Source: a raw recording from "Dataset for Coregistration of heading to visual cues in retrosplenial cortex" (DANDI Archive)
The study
The authors image calcium activity in mouse retrosplenial cortex, in local neurons or in incoming axons, while a motor turns a chamber with visual cues around an awake, head-fixed mouse. It walks with the air-floated floor, so its heading relative to the cues changes while its head stays still. They ask how this region aligns the sense of heading with visual landmarks.

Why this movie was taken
It is one of many recordings, not chosen for what it shows. Male mouse SKKS094 (Slc17a7-Cre) has virally delivered GCaMP (6s in the file, 7b in the paper) in axons and boutons coming from the anterodorsal thalamic nucleus; they brighten when active. Identical cues are on opposite walls; whether the lights were on is not recorded. One grey fluorescence panel, 380 by 380 pixels, 1.82 µm per pixel (about 690 µm across). The 180 frames are 0.3 s apart, each averaging 3 raw frames, binned 2x2 and lightly smoothed, with fixed contrast and no motion or bleaching correction. The excerpt covers 540 of 7550 raw frames; orientation may be rotated or mirrored. Chamber still 0 to 3.8 s, then turning at about 19 degrees/s to 53.7 s; full turns completed at 22.5 and 41.0 s.

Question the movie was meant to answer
Does the activity of these thalamic axons vary with the mouse's heading relative to the cues, and if so how?

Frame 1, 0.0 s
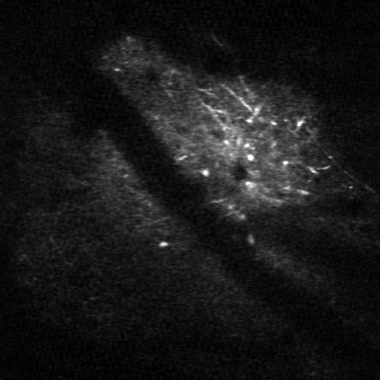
Axons from head direction cells of the anterodorsal thalamus arborise here in retrosplenial cortex, probably in its superficial layers, where they would deliver the sense of heading to local dendrites. In other work, each such cell fires most around one preferred heading; vestibular and self-motion signals update this code, and visual landmarks anchor it. Spikes admit calcium into the axon and its boutons, and GCaMP brightens, with a decay that outlasts the spikes.

Turning the cues around a head-fixed mouse removes rotational vestibular input, so the test is whether each axon responds at a particular heading and does so again on the next turn. Because opposite walls carry identical cues, landmarks alone could produce two responses half a turn apart.

The chamber is still, so heading is constant. Thin processes and compact spots stand out from a diffuse haze of unresolved neuropil on one side of a broad unlabelled band, probably a large surface vessel; the far side is dimmer. The small dark hole is probably a penetrating vessel. The roundest spots, near 10 µm, exceed ordinary boutons and may be swellings or heavily filled structures. One frame cannot separate firing from strong expression, so brightness now gives only a baseline.

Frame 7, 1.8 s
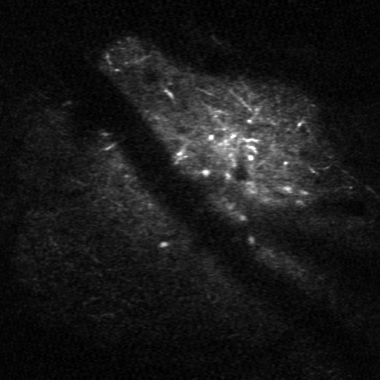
One set of thalamic axons falls quiet while another becomes active, although the chamber has not moved. The long straight processes in the brightest part of the arbor fade from about 0.9 s, gradually, as calcium clearance and GCaMP decay would allow. From 1.2 to 1.5 s, curved segments and spots beside the penetrating vessel brighten, with a short rod farther off, a cluster at the large vessel's edge and fibres just across it. Some of the earlier brightness therefore probably reflected recent firing rather than strong expression.

If these axons carry heading, the swap suggests the represented direction shifted without cue rotation, perhaps through self-motion signals during an attempted turn, which is not visible here. A small change in focal depth could also exchange thin axons; the unmoved vessels and several persistent round spots argue against a large one. Only recurrence at matching headings can show tuning.

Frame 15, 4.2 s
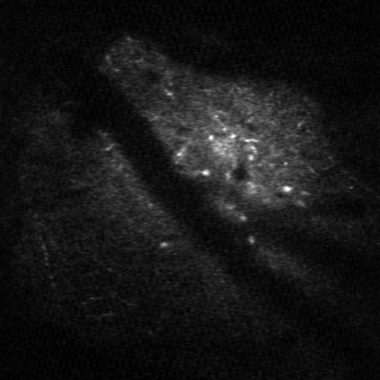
The axons that became active while the chamber was still are now losing calcium, and others are starting to gain it. The curved segments beside the penetrating vessel, the rod and the cluster at the large vessel's edge hold their signal to about 3.3 s, then dim through 4.2 s. The long straight processes have nearly vanished. A compact spot beyond the penetrating vessel brightens from about 3.0 s, and by 4.2 s a beaded axon appears across the large vessel, its dots probably a row of boutons. Opposite changes in different axons argue against uniform bleaching or dimming, though a small focal shift remains possible.

The chamber began turning at 3.8 s and has moved only about 8 degrees. Head direction tuning is typically broad, so this may be the represented heading starting to leave one group's preferred range. But the spot's rise preceded rotation, and the slow GCaMP decay means the fading group probably reduced its firing earlier, so cue motion cannot explain everything.

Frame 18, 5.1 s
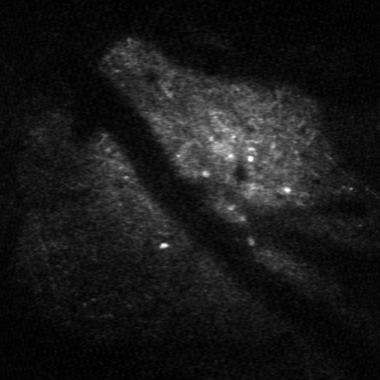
The handover between axon groups continues as the cues turn through about 25 degrees. The cluster at the large vessel's edge and the segments near the penetrating vessel keep losing calcium, most clearly by 4.8 s. Meanwhile the round spot beside that vessel brightens, a neighbouring spot across from it emerges at 4.8 s, and a compact spot across the large vessel climbs steadily. At 5.1 s a thin fibre appears at the arbor's outer edge. This is what differently tuned head direction axons would produce as represented heading moves, with the fading group now probably firing little.

The beaded axon across the large vessel holds its signal to 4.8 s and falls to about half by 5.1 s, as calcium clearance and GCaMP decay after a short burst would allow. However, brightness on both banks dips at 4.2 s and recovers by 5.1 s, while the tissue slides 1 to 2 µm sideways just after rotation begins. Brain movement, with some change in depth, therefore probably contributes to this exchange. The bright spots that grow over several frames are stronger evidence for activity, but heading tuning remains untested until they recur.

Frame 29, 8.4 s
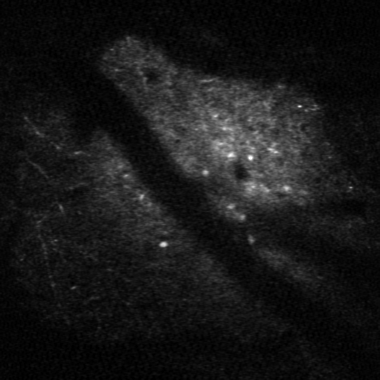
A new group of thalamic axons is becoming active as the cues reach nearly a quarter turn, about 87 degrees. Across the large vessel, long thin axons emerge faintly around 6.6 s and are distinct by 7.8 s; two can each be followed for about 130 µm, as expected when spikes admit calcium along an axon's whole length. They may be branches of one axon or several similarly tuned ones. The beaded axon of 4.5 s also regains more than half its signal by 7.8 s, only about 65 degrees after its first response. A bouton-like cluster at the bright arbor's outer edge appears by 7.2 s, and a short segment beside the penetrating vessel brightens by 8.4 s.

The earlier group is losing calcium: the compact spot beyond the penetrating vessel fades from about 6.3 s, while the round spot beside it stays bright until about 7.2 s and then weakens. These staggered changes, with stable vessel outlines, favour successive firing over refocusing. If tuned to heading, the new axons should recur near 26 to 27 s; an extra response near 17 s would suggest the matching cues drive them.

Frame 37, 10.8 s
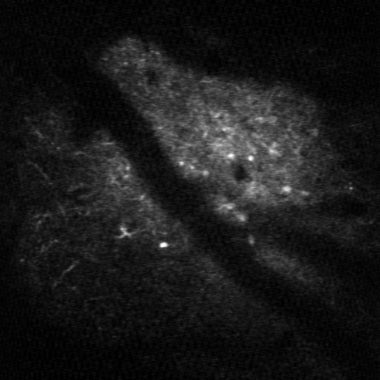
Another handover between thalamic axons takes place as the cues go from about 87 to 135 degrees. The long axons across the large vessel lose about two thirds of their signal by 10.2 s, and the outer-edge cluster fades over about two seconds, as calcium clearance and GCaMP decay would allow. A segment beyond the penetrating vessel stays active throughout. Across the large vessel, a branched axonal structure appears faintly at 10.5 s and brightens sharply by 10.8 s. Far-bank fibres and a row of bouton-like spots along the near bank join it, as expected if represented heading enters another group's range.

The long axons also brighten again at 10.5 to 10.8 s, only about 60 degrees after they peaked. Such a quick return fits neither one narrow preferred heading nor cues half a turn apart, and the shared onset could include a small focal shift. The near-bank spots lie close to the boutons active before rotation but do not match them, so they are probably different axons. The compact spot across the vessel stays bright, suggesting broad tuning or strong expression. Heading tuning predicts the new group's return near 29 s.

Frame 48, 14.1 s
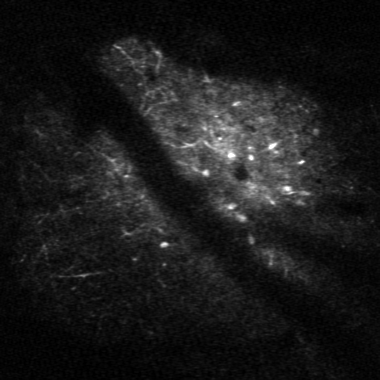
Thalamic axons hand over in turn as the cues pass a half turn, from about 135 to 198 degrees. The branched axon across the large vessel holds its calcium signal to 12.0 s, then fades, so its response outlasted a brief flicker. A long fibre near it and bouton-like spots at the arbor's outer edge peak around 12.3 to 12.6 s and weaken by 13.5 s. Curved axons beside the large vessel then emerge, and by 14.1 s they are strong, joined by branching fibres at the arbor's narrow end, rod-like segments and a straight fibre across the vessel.

Such staggered peaks fit neighbouring preferred headings, but the outer-edge spots are the same cluster that peaked near 7.5 s, and the long axons of 7.8 s are active again too. That is a repeat after about 60 to 100 degrees, which neither a single narrow preferred heading nor cues half a turn apart predicts; represented heading may have moved differently from the chamber. Several long-visible spots brighten with the last group, so shared arousal or slight refocusing may add to it, though vessel outlines hold steady. Heading tuning predicts the last group's return near 32.7 s; cue-driven firing would add a response near 23.4 s.

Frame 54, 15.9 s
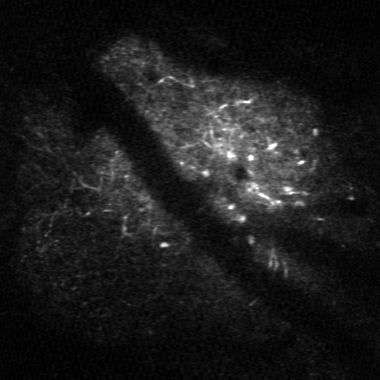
Another handover between thalamic axons is under way as the cues turn from about 198 to 233 degrees. The branching fibres at the arbor's narrow end lose calcium by 15.0 s, the straight fibre across the large vessel is gone by about 15.6 s, and the curved axon beside that vessel weakens but persists. A wavy axon near the narrow end and a rod-like segment then emerge at 15.3 s and strengthen through 15.9 s. Segments beside the penetrating vessel, short parallel fibres farther along the large vessel and branching fibres across it follow at 15.6 to 15.9 s.

This sequence fits represented heading moving into the next group's range. However, detail softens around 14.7 to 15.0 s and then sharpens, so slight refocusing may exaggerate the exchange; growth over several frames in selected axons still favours firing. Heading tuning predicts this group's return near 34.5 s, whereas matching cues would add a response near 25 s.

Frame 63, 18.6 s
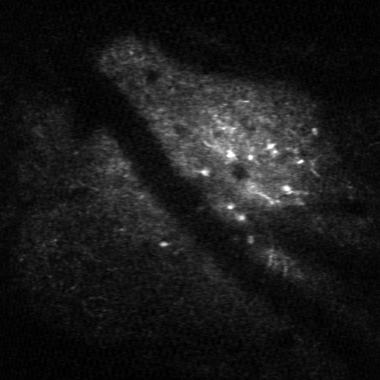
The axons that peaked near 233 degrees are losing calcium as the cues turn to about 285 degrees, and few others take their place. The wavy axon near the narrow end and the branching fibres across the large vessel stay strong at 16.2 s, weaken by 16.8 s and are mostly gone by 17.4 s. Segments beside the penetrating vessel fade more slowly, suggesting later or longer firing. At the arbor's outer edge, a small branched axon becomes distinct at 17.4 s, strengthens by 17.7 to 18.0 s and persists, as expected if its preferred heading is being approached. It should return near 36 s.

The long axons of 7.8 s give no clean test of the matching cues. They were active again from about 10.8 to 13.5 s and still show a fluctuating half of their first signal near 16.8 s, then fade. No strong fresh response marks the half turn, but so long a span of partial activity implies broad tuning, repeated bursts or a represented heading that moves unlike the chamber. Softer fine detail from 17.4 s means that a slight focal shift could hide thin fibres. The persistent round spots remain poor indicators of heading.

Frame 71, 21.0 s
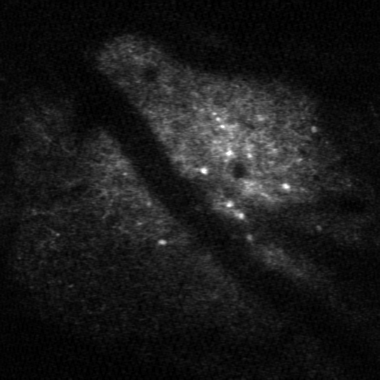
Most of the thalamic axons in the previous group are falling quiet as the cues turn from about 285 to 331 degrees, and replacements are weak. The branched axon at the arbor's outer edge stays distinct at 18.9 s, weakens by 19.5 s and is nearly gone by 20.1 s, so its strong response spanned only about 50 degrees of rotation, as a heading-tuned axon could produce. The segment beyond the penetrating vessel and the parallel fibres along the large vessel fade more gradually, as expected from slow calcium clearance and GCaMP decay.

Several round spots toward the outer edge also dim while those at the large vessel's edge hold, so some spots I treated as poor heading indicators may carry activity after all. The tissue slides about 4 µm sideways during this interval, so a change in depth may also have altered which thin axons can be seen.

By 21.0 s a short row of bouton-like spots sharpens within the arbor and faint fibres emerge across the large vessel. One follows the course of the long fibre that peaked near 12.6 s, almost half a turn ago, so a cue-driven repeat may be starting; heading tuning predicts these fibres' return near 39.7 s.

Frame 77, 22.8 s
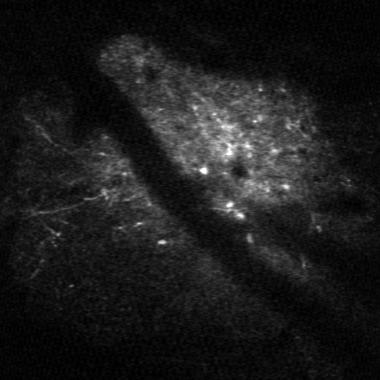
A large group of thalamic axons becomes active just before the cues complete their first turn, from about 331 to 366 degrees. Across the large vessel, a long branching axon, finer fibres and a rod rise between 21.0 and 21.3 s, together with a straight fibre at the vessel's near edge. They stay visible, but the straight fibre and those on the far bank weaken by 22.8 s as calcium clears. A small branched axon and spots then emerge at the arbor's outer edge at 22.5 to 22.8 s, probably the next preferred heading.

Part of the long axon follows the fibre that peaked near 12.6 s, at about 170 degrees, and it now peaks near 350 degrees. A repeat half a turn apart is what matching cues could produce, although most of its companions are new. By contrast, the straight processes and the edge cluster that were active before rotation have not returned as the starting heading is reached; the straight fibre lies at a different part of the vessel's edge. The first full turn therefore gives no support here for a repeating heading map. The abrupt, shared onset could include refocusing, but steady vessel outlines and staggered fading favour firing. Heading tuning predicts a return near 40 s.

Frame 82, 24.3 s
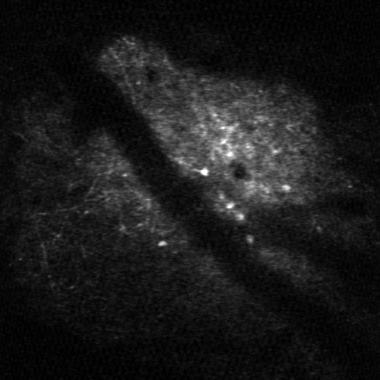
Thalamic axons hand over again as the cues begin a second turn, from about 6 to 35 degrees. The long axon across the large vessel loses calcium gradually, leaving a faint trace by 24.3 s, and its neighbours and the small branched axon at the outer edge fade by about 23.7 s. The straight fibre at the vessel's near edge disappears by 23.7 s while the round spots beside it stay bright.

From 23.4 to 23.7 s, curved segments and bouton-like spots appear on the far bank, with a short process leading to the round spot at the vessel's edge and fine fibres at the narrow end. The process and the far-bank segments across from it have been active together before, near 11 s and again near 16 s. Those responses fell at about 140 and 240 degrees, against 30 now, so this set is neither locked to one heading nor simply repeating every half turn. Its joint return suggests axons that share a preferred heading, while the represented heading they follow may be moving differently from the chamber. Slight refocusing could also reveal thin fibres together, though staggered fading still favours changes in firing.

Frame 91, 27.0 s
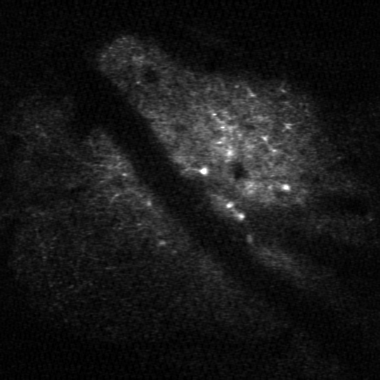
A group of thalamic axons across the large vessel becomes active again as the cues pass about 65 degrees. Its signal is weak at 25.2 s; by 25.8 s a long axon spans nearly 190 µm, with branching fibres near its end and a curved segment beside them. This axon was already active from 21.3 to about 23 s, near 340 to 10 degrees, and dimmed to about half in between. It thus brightened twice roughly 75 degrees apart, which one narrow preferred heading would not explain.

It does not give the predicted return of the long axons of 7.8 s. It runs close beside one of them but diverges by several micrometres along part of its course, and the companion fibres of 7.8 s are missing. That failed recurrence weakens a strictly repeating heading map, although the tissue has moved since then and a slightly different depth could hide thin axons.

The axons lose about half their signal by 27.0 s. Outer-edge axons and boutons strengthen from 26.4 s, but not at the places active near 7.5 s, so they are probably other axons. The compact spot across the vessel dims where it previously stayed bright, so its activity does not simply repeat either.

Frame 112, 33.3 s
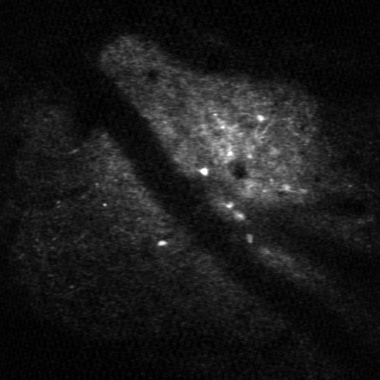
Successive groups of thalamic axons gain and lose calcium as the cues turn from about 88 to 210 degrees, but the first turn's order does not return. A curved segment beyond the penetrating vessel and a branched one at the outer edge are active at 28.2 s and mostly faded by 29.1 to 30 s; neither is the segment that was active near 9.3 s, which stays quiet. An outer-edge segment strengthens through 29.1 s, gains a second limb by 29.7 to 30.0 s and then fades; parallel fibres deeper in the arbor follow at 31.2 s and persist.

The branched axon across the large vessel does not return near 29 s, nor do the narrow-end fibres near 32.7 s. These failures weaken a strictly repeating heading map; the represented heading may have drifted relative to the cues, or the tissue's earlier movement may have put these axons out of focus. By 33.3 s, spots on both banks brighten. The compact spot across the vessel rises sharply at about 210 degrees, roughly half a turn from the heading of its first rise near 5 s, as matching cues could produce. Because the process attached to the vessel-edge spot vanishes and another spot changes shape, slight refocusing could contribute to this last exchange.

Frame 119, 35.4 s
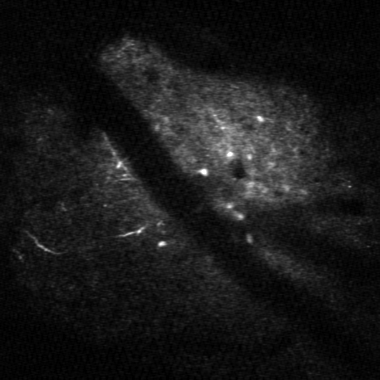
A new group of thalamic axons becomes active across the large vessel as the cues turn from about 210 to 251 degrees, after a lull. The parallel fibres deeper in the arbor lose their remaining signal by 33.9 s, and little replaces them until 34.8 s. Then a curved axon far from the vessel, another nearer it and a fibre along its far bank emerge faintly, and all strengthen through 35.4 s. Fine fibres at the narrow end follow more weakly.

These are not the branching fibres and wavy axon that were active at similar headings one turn earlier, near 15.3 to 16.2 s. Those stay quiet, and so do the rod-like and parallel fibres that accompanied them. The same heading has therefore called up a different set of axons, which a strictly repeating heading map does not predict. The represented heading may have drifted relative to the cues, or the tissue's movement since the first turn may have exchanged which axons lie in focus.

The penetrating vessel's outline changes by 35.4 s, so slight refocusing may contribute, but graded growth in separate axons favours firing.

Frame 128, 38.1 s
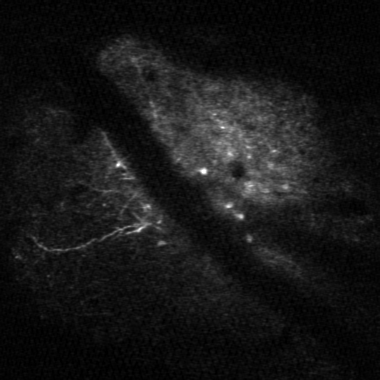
One long thalamic axon dominates across the large vessel as the cues turn from about 251 to 304 degrees. Its two separate curved pieces join by 36.6 s into a continuous process roughly 240 µm long, so the two axons I described last time are probably one. Finer branches beside the vessel follow by 37.2 s and persist, while fibres along the near bank toward the narrow end become clearer.

Spikes should admit calcium along an axon almost at once, so this piecemeal filling suggests the missing stretch moved into focus or rose above the haze with repeated firing. The fading round spots and the penetrating vessel's changed outline favour some refocusing.

The outer-edge branched axon expected near 36 s does not return, further weakening a strictly repeating heading map. The long axon itself follows a course not seen before: it lies well away from the long axons of 7.8 s and 25.8 s, and it was silent one turn ago near 16 to 19 s. It therefore says nothing yet about repetition, whether each turn or each half turn.

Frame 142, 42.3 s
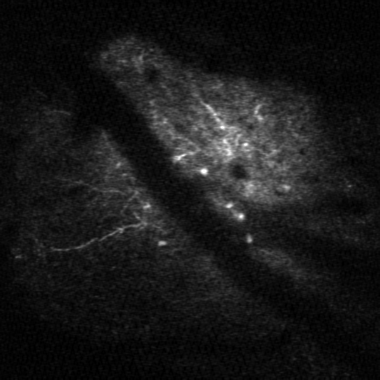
Thalamic axons around the penetrating vessel become active as the cues finish their second turn, from about 304 to 385 degrees (25 degrees into the third). Curved fibres there emerge by 40.8 s. By 41.7 s a straight axon leads into them, with a short branched process at the large vessel's near edge and a curved segment toward the outer edge; all persist to 42.3 s, as sustained firing or slow GCaMP decay would allow.

The branched process at the vessel's edge and the straight axon match structures active in the first second, before rotation, so they have probably returned within about 15 degrees of the same heading two turns later. This supports heading tuning. They were silent when the first turn ended near 22.5 s, however, so the return is not regular; drift of the represented heading or a different depth then could explain the gap.

The long axon across the vessel weakens by 40.2 s, then partly recovers. Fine detail softens and returns with it, so refocusing may explain that dip and exaggerate the new onset. If its signal reflects continued firing, its span of well over 90 degrees implies broad tuning or an unstable heading code.

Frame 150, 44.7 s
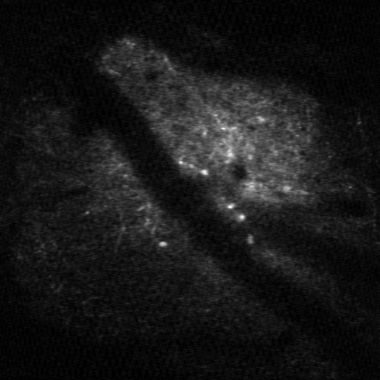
The axon group around the penetrating vessel is falling quiet as the cues turn from about 25 to 72 degrees of the third turn. The branched process at the large vessel's near edge and the curved segment toward the outer edge fade by about 43.5 to 43.8 s. The straight axon weakens more slowly, and the long axon across the vessel is essentially gone by 44.4 s, as expected from slow calcium clearance and GCaMP decay. Two compact spots that brightened together near 33.3 s are also bright around 43 to 44 s, roughly half a turn later, as matching cues could produce.

Replacements appear only at 44.4 to 44.7 s: short fibres on the far bank, a fibre along the narrow end and a beaded process leading to the round vessel-edge spot. The process and far-bank fibres were active together near 11, 16 and 24 s. Their headings were about 140, 240, 30 and now 70 degrees, so a fixed lag of one turn does not explain them; they return as a set, but at varying headings. The abrupt onset could include refocusing.

The long axons of 7.8 s have not returned near 44.3 s either, which weakens strict heading tuning.

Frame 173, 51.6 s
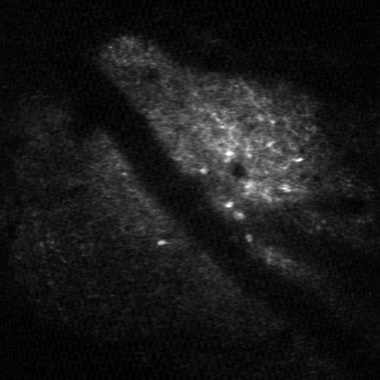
Thalamic axons at the arbor's outer edge fire in turn as the cues pass from about 72 to 206 degrees of the third turn. A rod-like segment is bright by 45.9 s, gains a second limb by 47.1 s and largely fades by 48.0 s. It is one of the rod-like segments that switched on near 13.8 s, at about 194 degrees, so its response near 90 degrees now is out of place. It is not the two-limbed segment active at 27 to 30 s, which lies nearer the arbor's border.

From 48.3 s, near 142 degrees, a beaded axon about 125 µm long and a nearby branched process appear. The branches dim faster, while the axon fades through 51.6 s, consistent with calcium clearance and GCaMP decay after firing. The axon passes beside the segment of 27 to 30 s, almost one turn later, but their courses differ, so identity is uncertain.

From 51.0 s the rod-like segment, its neighbouring spot and, weakly, other members of the 14 to 20 s group brighten again. This second rise comes near 196 degrees, two turns after their first and within a few degrees of it, as heading tuning predicts. The group was silent one turn ago near 32.4 s and fired early at 45.9 s, so the represented heading may be drifting, or focus may have returned to a similar plane.

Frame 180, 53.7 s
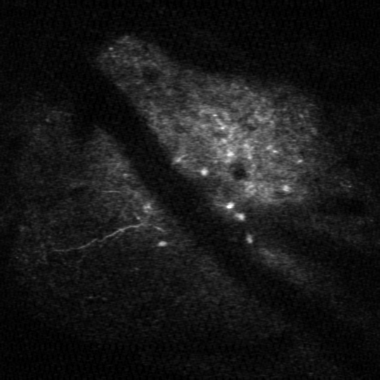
A long thalamic axon across the large vessel becomes active again as the cues turn from about 206 to 247 degrees, while the outer-edge axons fall quiet. The outer-edge segment and its neighbouring spot lose about half their calcium signal by 52.8 to 53.1 s. The long axon is absent at 53.1 s, visible along about 170 µm at 53.4 s and brighter at 53.7 s, when finer fibres join it near both banks. Such near-simultaneous filling suits spikes travelling along one axon better than the piecemeal appearance last turn did.

Its shape and place match the axon that emerged at 34.8 s, near 240 degrees, so it has probably returned almost exactly one turn later. Half a turn earlier, near 44 s, it was only fading from its previous long response and showed no new rise, which argues weakly against matching cues alone. It was also silent near this heading on the first turn, around 16 s. Steady vessel outlines favour firing, though refocusing locked to rotation remains possible.

With the outer-edge rise near 51 s, this is among the closest repeats here, supporting heading-dependent activity in at least some axons. Other axons failed to repeat, so a stable map across the whole arbor would need more turns.

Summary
Anterodorsal thalamic axons carry head direction signals to retrosplenial cortex. In other work each cell fires most around one preferred heading, set by vestibular and self-motion signals and anchored by landmarks. Spikes admit calcium and GCaMP brightens, with a decay that outlasts firing.

Here different axons were active in succession. While the chamber was still, long straight axons faded and others near the penetrating vessel brightened (0.9 to 1.5 s). After rotation began at 3.8 s, groups handed over every few seconds. Long axons across the large vessel were active near 7.8 s and again near 11 to 13.5 s, a branched axon at 10.8 s, curved, rod-like and narrow-end axons at 14.1 s, and a large group at 21.3 s. The tissue slid about 5 µm sideways between 17.4 and 21 s.

Later, only some axons returned: part of the group active before rotation at 41.7 s, rod-like outer-edge segments of 14 s at 45.9 and 51.6 s, and a long axon of 34.8 s at 53.4 s. Others did not. Some round spots stayed bright throughout; others rose and fell.

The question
Partly. Axon activity changes as the cues turn, but repetition by heading is patchy. Three repeats fit heading well. The long axon across the large vessel switched on near 240 degrees at 34.8 s and at 53.4 s, one turn apart. The rod-like segments switched on near 194 degrees at 13.8 s and near 196 at 51.0 s, two turns apart. A process and straight axon active in the first second returned within about 15 degrees at 41.7 s, also after two turns. Each was silent at one intervening or earlier pass through that heading.

Other repeats do not fit. A long fibre peaked near 170 and 350 degrees (12.6 and 21.9 s), and two compact spots brightened near 33 and 43 to 44 s, half a turn apart, as matching cues could produce. A near-bank process and its far-bank partners were active at 11, 16, 24 and 45 s, at unrelated headings. The long axons of 7.8 s and the branched axon of 10.8 s did not return on later turns.

Across the whole field, the pattern of active axons showed no clear rise in similarity after exactly one turn. The same measurement found such a rise in two of three comparison recordings, one of them from this mouse. With fewer than three turns, unknown lighting and tissue movement, this movie cannot establish tuning or its stability.

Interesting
1. Axons exchanged activity at 0.9 to 1.5 s with the cues still. The represented heading may have shifted through self-motion signals during an attempted turn, or arousal may have changed. I am moderately sure this was activity, but unsure of the cause. Recording floor movement, pupil size and focal depth during still periods would test it.

2. Several sets were active twice only 4 to 5.5 s apart, or about 75 to 105 degrees: an outer-edge cluster (7.5 and 12.5 s), the near-bank process (11 and 16 s), a long axon (22 and 25.8 s) and the rod-like segments (45.9 and 51.3 s). The represented heading may drift or jump relative to ambiguous cues. Some retrosplenial neurons in rats take on two- or fourfold tuning that mirrors the symmetry of their surroundings (PMC9761682), but whether these thalamic axons could do so is a guess. I am fairly sure of the repeats; my confidence in the cause is low. Many turns with one distinctive cue, decoding heading from all axons together, would test this.

3. Round spots, some near 10 µm, often outlasted the thin axons, yet the one across the large vessel more than halved and recovered, and one beside the penetrating vessel fell to about a third. They may be swollen or overfilled axons that still carry calcium signals. I am fairly sure of the changes, but not of their cause. A calcium-independent red marker, depth stacks and later histology would separate these.

